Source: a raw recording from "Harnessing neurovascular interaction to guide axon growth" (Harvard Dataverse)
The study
The authors grow microvessels from human brain endothelial cells (hCMEC/D3, unlabelled) and GFP-labelled human brain vascular pericytes in a collagen/hyaluronan hydrogel inside a microfluidic device, for use in spinal cord repair work. No neurons or axons are described in this assay.

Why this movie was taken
It is one of many recordings in a barrier assay. 4-kDa FITC-dextran is perfused through the gel, outside the vessels, with or without 10 U/mL thrombin, and several stage positions are filmed. The file name indicates static culture (read as grown without flow) and names no thrombin; the paper gives day 5. Fields from one device may overlap, and a field need not contain a lumen. Single panel, one confocal plane, 488 nm fluorescence in grey: GFP (bright cells) and dextran (diffuse signal) share the channel; anything the dye does not enter would look dark. 59 frames, 61.1 s apart, 0 to 59.0 min; 0.82 µm/pixel as captioned. Time 0 is frame 1; perfusion onset and pump rate are unrecorded. Smoothed and shrunk, fixed contrast, gamma 0.7. Not registered, so gel or focus drift can move cells or take them out of the plane; abrupt view changes or horizontal seams would be imaging artefacts.

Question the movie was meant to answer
How does dextran signal change over time in the gel and within any microvessel lumen in the plane?

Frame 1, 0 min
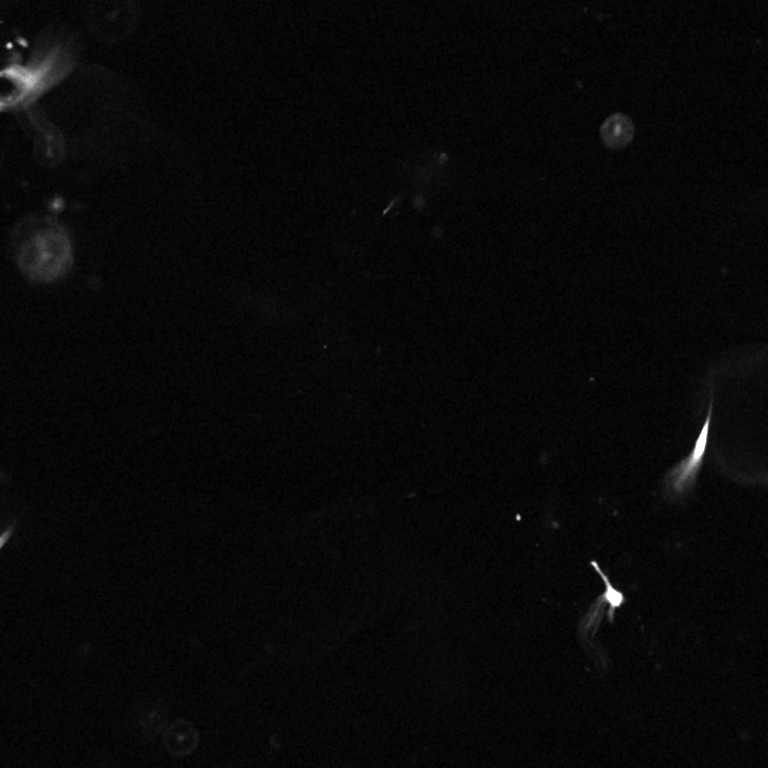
The system is a small piece of engineered brain microvasculature: human brain endothelial cells that assemble into tubes within a collagen/hyaluronan gel, and pericytes that can settle along those tubes and extend processes over them. In brain capillaries, tight junctions between endothelial cells strongly restrict paracellular passage of small hydrophilic solutes, and pericytes help maintain that restriction. The assay tests the barrier from the outside in: 4-kDa dextran should spread readily through the hydrated gel, while a sealed lumen should stay darker than its surroundings and a leaky one should fill.

At this moment the gel is essentially dark, so little detectable dextran has reached this plane. The signal is therefore mostly pericyte GFP. One pericyte has a compact body with a thin process about 30 µm long and fainter extensions leaving the focal plane; another is spindle-shaped, lying beside a faint, broad arc. Near the upper-left edge, a bright cell curves around a small dark space, which could be a vessel cross-section, a vacuole or simply a gap. The pale ringed discs are probably out-of-focus rounded cells or debris. Because the endothelium is unlabelled and there is no dye outside it yet, no lumen can be identified and barrier function cannot be judged.

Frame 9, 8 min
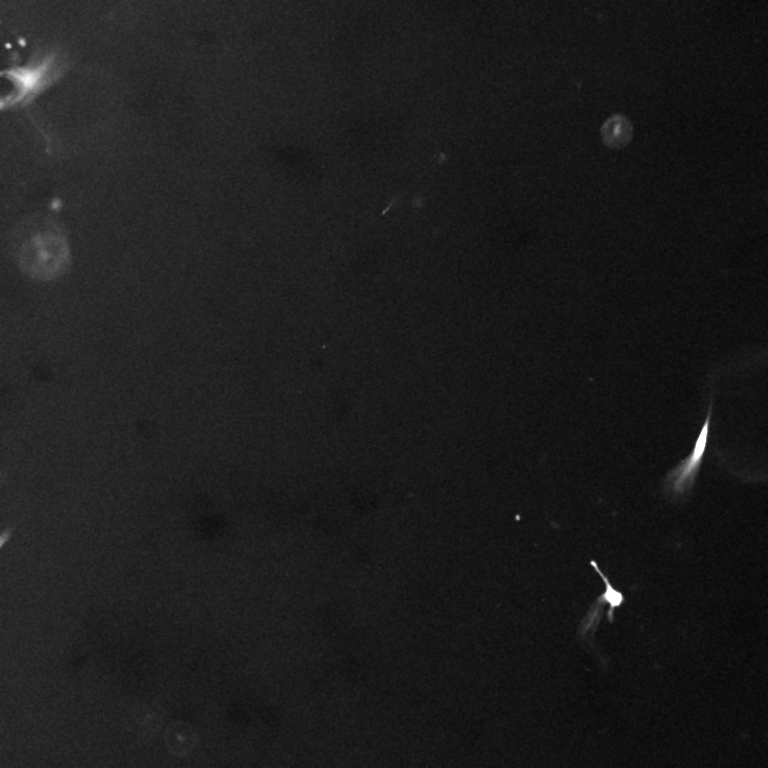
Dextran is now entering the gel, and the dye front has a direction. Signal starts rising on the left between 1 and 2 min and on the far right only at about 4 min, then climbs steadily everywhere; at 8 min the far right still holds only about a quarter of the left's signal, so the source probably lies beyond the left side. The whole width, roughly 0.63 mm, is reached rather fast for diffusion alone: 4-kDa dextran diffuses at about 150 µm²/s even in free water (PMC3821608). Slow flow through the gel, or dye arriving from other depths, probably helps.

As the gel fills, soft-edged dark patches emerge from about 4 min, some a few tens of micrometres across. The dye is partly excluded there, most simply by unlabelled endothelial cells, since intact membranes keep dextran out; obliquely cut or out-of-focus vessels could look similar. None has a clear wall, so none can be called a sealed lumen. The space inside the upper-left cell is dark only against its bright rim; it is already about as bright as the gel, so it gives no sign of excluding dye, although glow from the rim adds to it. Beside the spindle-shaped pericyte, the arc encloses gel that has so far received little dye, so this says nothing about a barrier. The pericytes keep their shapes.

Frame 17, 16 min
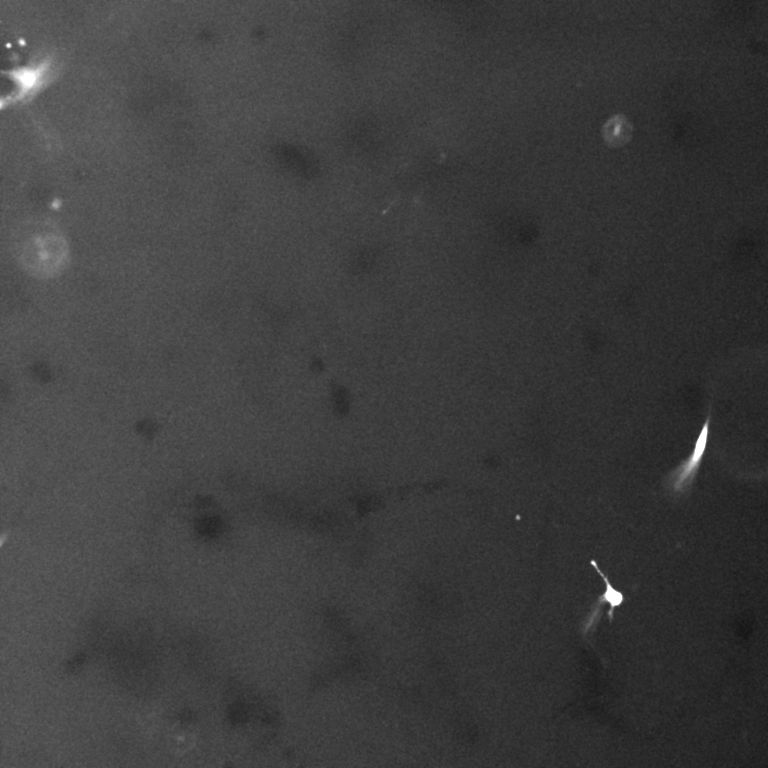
Dextran keeps spreading through the gel and its supply is still building up: the signal rises faster than before on both sides. The far side, which began filling at about 4 min, now holds nearly 40% of the left's signal, against about a quarter at 8 min. The gel is therefore still loading, not at a uniform concentration. The profile fills in faster than diffusion alone predicts; slow movement of fluid from left to right, or dye entering from other depths, would explain it.

This filling reveals more of the unlabelled cells by exclusion: dark patches sharpen as the surrounding matrix brightens, and new ones appear toward the right as dye builds up there. In the lower middle, several line up in an irregular, roughly 280 µm streak. This could be a cord of endothelial cells or a vessel grazing the plane, but without paired walls around a distinct interior it cannot be called a lumen.

Beside the spindle-shaped pericyte, the gel enclosed by the arc brightens much like its neighbours, arguing against a sealed, dye-free space there. The upper-left cell's space has also brightened with the gel, to about nine-tenths of it, so it is not clearly dye-free either; its rim is now less complete. The compact pericyte keeps its body and thin process; its fainter extensions mainly lose contrast against the brighter gel, which need not mean retraction.

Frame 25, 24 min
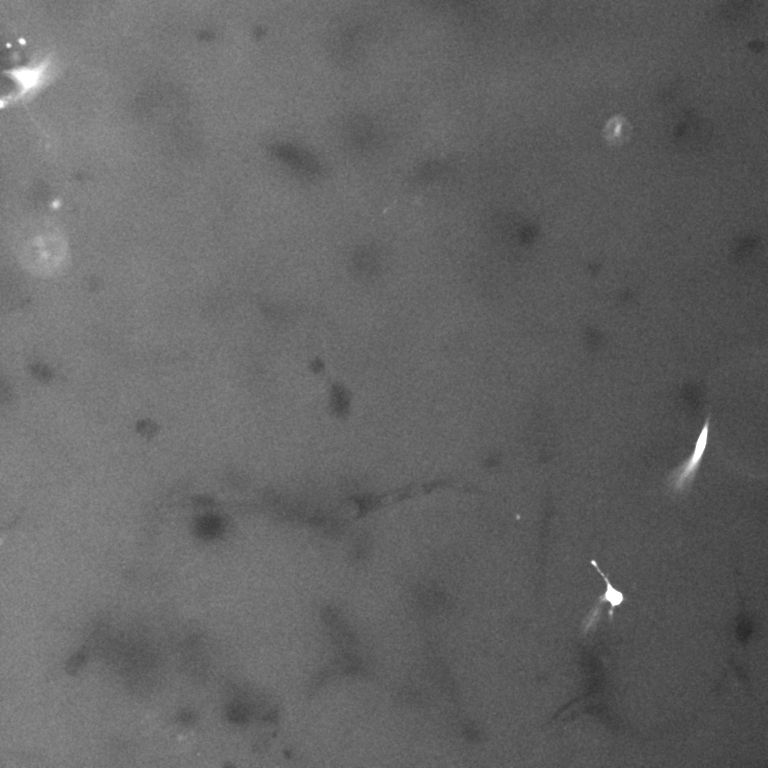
Dextran is still loading the gel, rising smoothly everywhere with the left still ahead, so the supply continues and the matrix has not equilibrated. The dye now acts as a negative stain, showing more of the unlabelled cells' shapes. Below the compact pericyte, a dark body resolves into a stem with thin, splayed processes; another branched silhouette stands out in the lower middle. Tapered branches suggest spread cells, probably endothelial, rather than debris or holes, although a pericyte without GFP would look similar.

The 280 µm streak narrows at its right end into a thin, beaded strand, which favours a cord of cells or linked processes. Small paler gaps within it could be gel between cells; no continuous, walled interior appears, so barrier function still cannot be read.

The silhouettes stay dark relative to the gel, consistent with intact membranes. Their own signal rises too, nearly doubling in the last 8 min, but in step with the gel, so the darkest hold at about half to two-thirds of its brightness. A constant ratio is what dye above and below the cells would give; progressive uptake into them should raise it, and it does not. The pericytes hold their shapes. One faint extension points toward the branched body, but contact is unproven.

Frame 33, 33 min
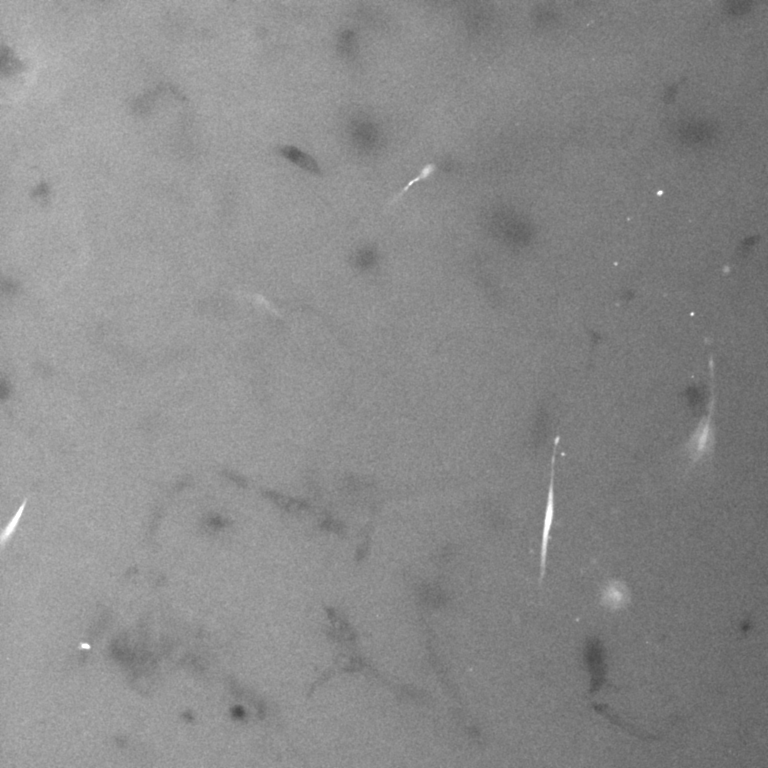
The imaged plane jumps to another depth in the gel between 26.5 and 27.5 min, so the cells have not rearranged. Two neighbouring fields of the same device shift at the same moment, which points to the stage or focus and not to anything the cells did. The compact pericyte blurs into a disc without moving, supporting the earlier reading of the pale discs as out-of-focus cells. The first spindle-shaped pericyte blurs too, and its upper process comes into view. Another, about 90 µm long, appears within one minute, far too fast for growth. It lies where a faint dark streak ran before, perhaps along an unlabelled cell. Over the next five minutes its lower end gradually becomes visible, to about 115 µm, while its upper tip stays in place, and pericytes in the upper middle slowly brighten; the plane is probably still settling after the jump.

The long streak loses its beaded right strand here while its left part resolves into separate dark segments, suggesting a cord or cell chain crossing depths obliquely. The branched silhouette persists in both planes, so it has thickness, but no walled interior shows.

Dextran keeps loading after the jump, with the left still ahead. Intensities across the jump are not directly comparable, and barrier function remains unreadable.

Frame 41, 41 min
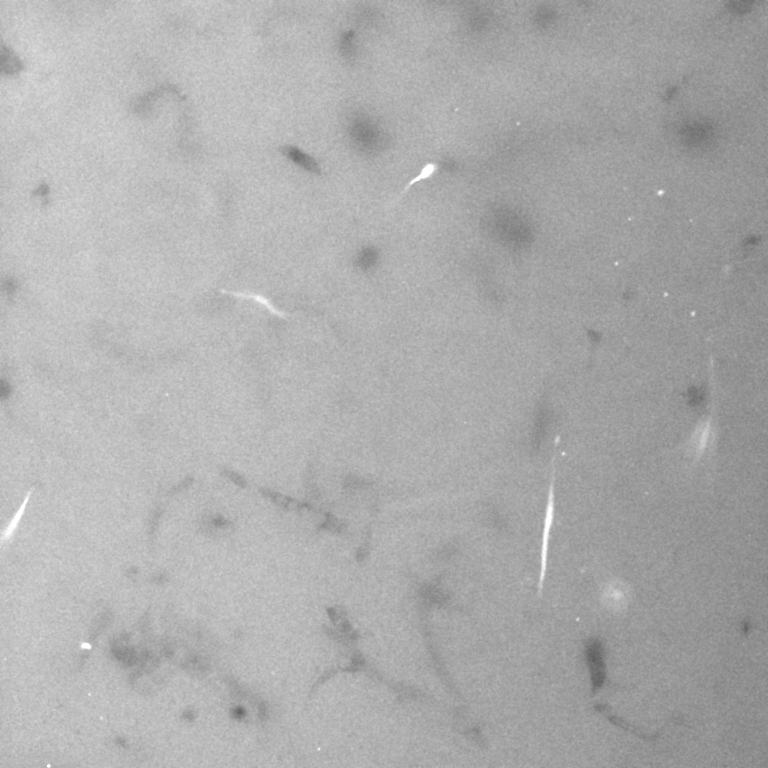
The gel is still taking up dextran: the matrix brightens smoothly from end to end, and both sides now gain at about the same rate, so the gradient has stopped growing although the left is still ahead. Supply continues and the gel has not equilibrated after 41 minutes. The unlabelled cells stay dark against it, so most still exclude dye.

The pericytes probably have not remodelled. The left-central one sharpens in place into a bent spindle about 60 µm long, while the upper-middle one shows a brighter body but loses the far end of its process. The long one shows about 10 µm more of its lower end as its upper process dims, and the lower-right disc fades. Such mixed changes, slowing as time passes since the jump, fit a focal plane settling through tilted cells better than growth, retraction or GFP induction.

In the lower middle, the branched silhouette and segmented cord show small paler spots within their dark outlines. These could be gel seen between cells or processes, or perhaps dye-containing vacuoles, which endothelial cells form by pinocytosis in other collagen gels (PMC7307772). Neither structure has a continuous walled interior, so lumen filling and barrier function remain unreadable.

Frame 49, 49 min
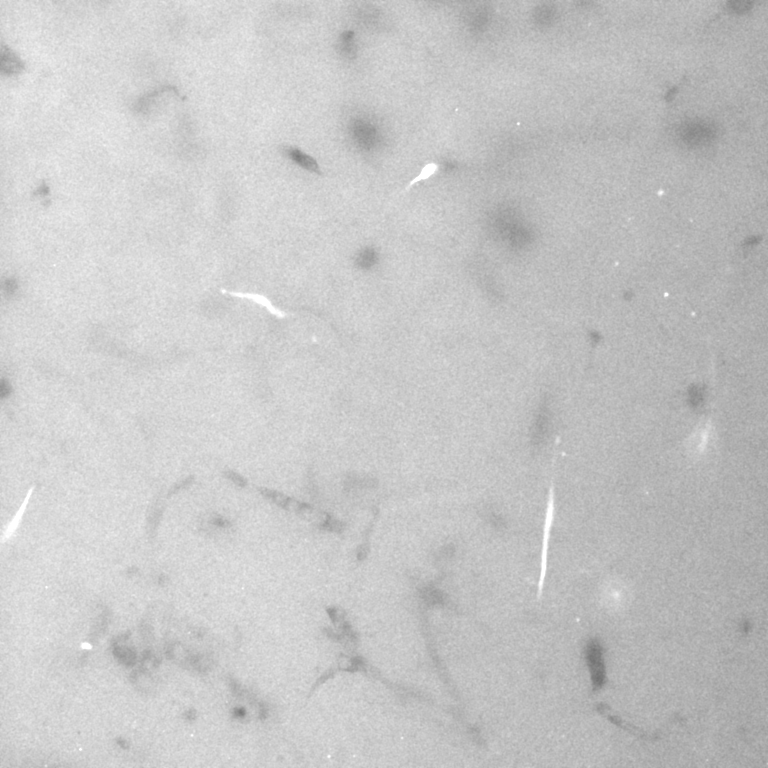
Dextran is still loading the gel, but more slowly near the source: the left's gain has dropped since 41 min while the far side's has dropped less, so the far side now rises faster. Its signal has climbed from about two-thirds to three-quarters of the left's, so the gradient is flattening as dye spreads. The unlabelled cells remain dark against the gel, so most still exclude dye.

The pale spots inside the segmented cord keep their thin dark rims, and one at the branch point of the neighbouring silhouette remains ring-like. None is brighter than nearby gel: the ring's centre stays at about 97% of it, as it has since the plane settled, while the gel itself has brightened greatly. Spaces that follow the gel so closely are more simply gel seen between cells than sealed vacuoles, which should lag behind it, although light from gel above and below blurs the test. They do not join into a continuous lumen, so the barrier remains unreadable.

The left-central pericyte keeps its length, and its brightness is now mostly added gel signal, so GFP changes cannot be read from it. The long one loses its upper process but keeps a faint tip bead in place, which fits drift and rising background better than retraction. A faint dark strand continues from the left-central pericyte's right end, perhaps an unlabelled cell's process alongside it; contact is unproven.

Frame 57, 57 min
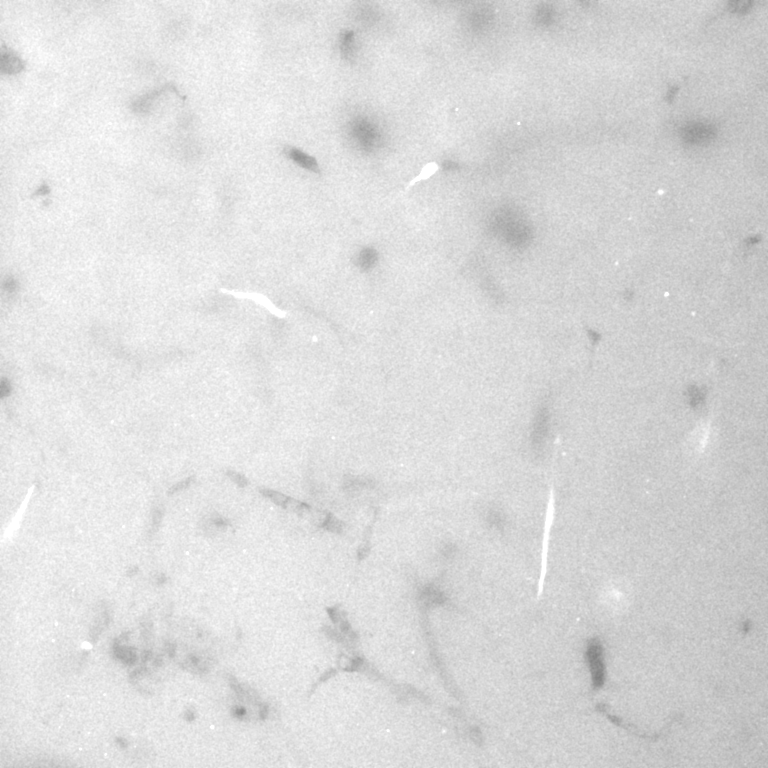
Dextran continues to load the gel without a plateau: the matrix brightens smoothly across the whole field, still ahead on the left, but the far side keeps gaining faster and has reached about 80% of the left's signal. After almost an hour the gel is therefore evening out while still filling. The unlabelled cells remain dark in the same places, so most still keep the dye out.

The pale spots in the segmented cord keep their dark partitions with much the same contrast as at 49 min, and the one at the branch point of the neighbouring silhouette remains a small ring. Both still match the gel closely in brightness and have not grown or fused, so gel between cells stays the simpler reading and a dye-containing vacuole only a possibility. That cell's long process runs toward the stem of the body beside it, suggesting a two-cell network, though a join is unproven in one plane.

A faint, broad dark band, roughly 200 µm long, arcs rightward from the upper-middle pericyte to another dark body. It could be an out-of-focus vessel or cord, but shows no walled interior. The pericytes keep their shapes. This field therefore reports gel loading and cell exclusion, not lumen leakage.

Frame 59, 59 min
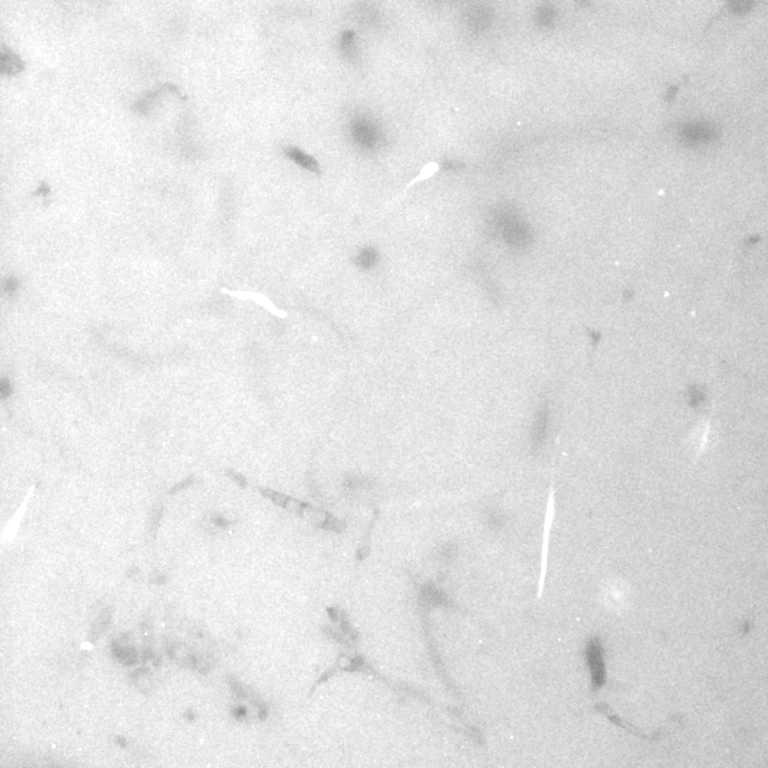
The gel is still taking up dextran as the recording ends: the whole field gains about 3% in these last two minutes, at the same pace as in the preceding ten, so loading has not reached a plateau. The far side stands at about 82% of the left's signal, so the gel has not equilibrated either. The unlabelled cells still exclude dye, and the pericytes keep their shapes and positions.

The segmented cord shows the same row of pale compartments separated by dark partitions. They could be gel between overlapping cells, the simpler reading because they match the gel's brightness closely, or dye-containing vacuoles, which in other collagen gels fuse to form a lumen (PMC7307772). No fusion is visible, and one plane cannot show whether the compartments are closed.

Over the hour, dextran filled the matrix from the left around mostly dye-excluding cells. Without an identifiable continuous lumen, this field cannot measure endothelial barrier function.

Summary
Endothelial cells and pericytes share a hydrated gel that 4-kDa dextran can penetrate, while intact cells largely exclude the dye. At 0 min the gel is nearly dark and mainly pericyte GFP shows. Between 1 and 2 min dextran enters on the left, and by about 4 min its first trace reaches the far side. The spread is faster than diffusion alone should allow, so slow left-to-right flow, or dye entering from other depths, probably contributes. As the gel fills, unlabelled cells, probably endothelial, appear as dark silhouettes. Between 26.5 and 27.5 min the imaged depth jumps, at the same moment as in two neighbouring fields, so different pericytes and clearer branched cells come into view; this is not rearrangement. Loading continues in the new plane to the last frame, slowing on the left after about 37 min. The far side rises from about a quarter of the left's signal at 8 min to about 82% at 59 min, so the gel is evening out but not equilibrated. Most unlabelled cells remain dark and in place, at a roughly constant fraction of the gel's brightness. Later changes in pericyte brightness and visible length are fastest after the jump and then level off, which fits a settling focal plane better than growth, retraction or GFP induction. No lumen forms or fills visibly.

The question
The movie answers the question partly. For the gel, the answer is clear in direction: dextran signal rises smoothly from 1 to 2 min, with the left ahead throughout (0, 16, 33, 49 and 59 min), and it is still rising by about 1.7% per minute at the end, so no plateau is reached. The size of the whole rise is less certain, because the plane changes at about 27 min and the display compresses bright differences. For a lumen, there is no answer. The segmented cord and branched silhouette (33 to 59 min) lack a continuous walled interior. The space in the upper-left cell brightens with the gel, to about nine-tenths of it, until it leaves the plane at about 27 min, so it is not clearly dye-free, though glow from its rim adds to it. The dark cells show exclusion by cells, not an endothelial barrier. The field therefore shows neither leakage nor tightness, and says nothing about thrombin.

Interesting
1. Rounded pale compartments lie in the segmented cord and at the branch point of its neighbour (33 to 59 min). They stay close to the gel's brightness, and the branch-point ring holds at about 97% of it, while the gel itself brightens greatly. That favours gel between cells over sealed vacuoles, which should lag, but vacuoles, a possible early step in lumen formation (PMC7307772), are not excluded. Confidence is low to moderate. Z-stacks with an endothelial membrane dye, followed by dextran washout, would show whether they are closed.

2. Several pericytes lie end to end with unlabelled dark structures: the upper-middle one meets a dark body, the left-central one continues into a dark strand, and the one at the left edge ends at a small dark body (49 to 59 min). Pericytes may be following endothelial cells; in other collagen gels they are recruited to endothelial tubes (PMC11219904). The alignment is moderately sure, contact and cell identity are not. CD31 staining in three dimensions, compared with randomised positions, would test it.

3. A broad dark band about 200 µm long arcs from the upper-middle pericyte to another dark body (faint from about 33 min, clearest at 57 to 59 min). It could be an out-of-focus vessel or cord, and is worth checking as a lumen candidate. Confidence is low. Refocusing through it, with a second tracer perfused inside the vessels, would show whether it is hollow and connected.

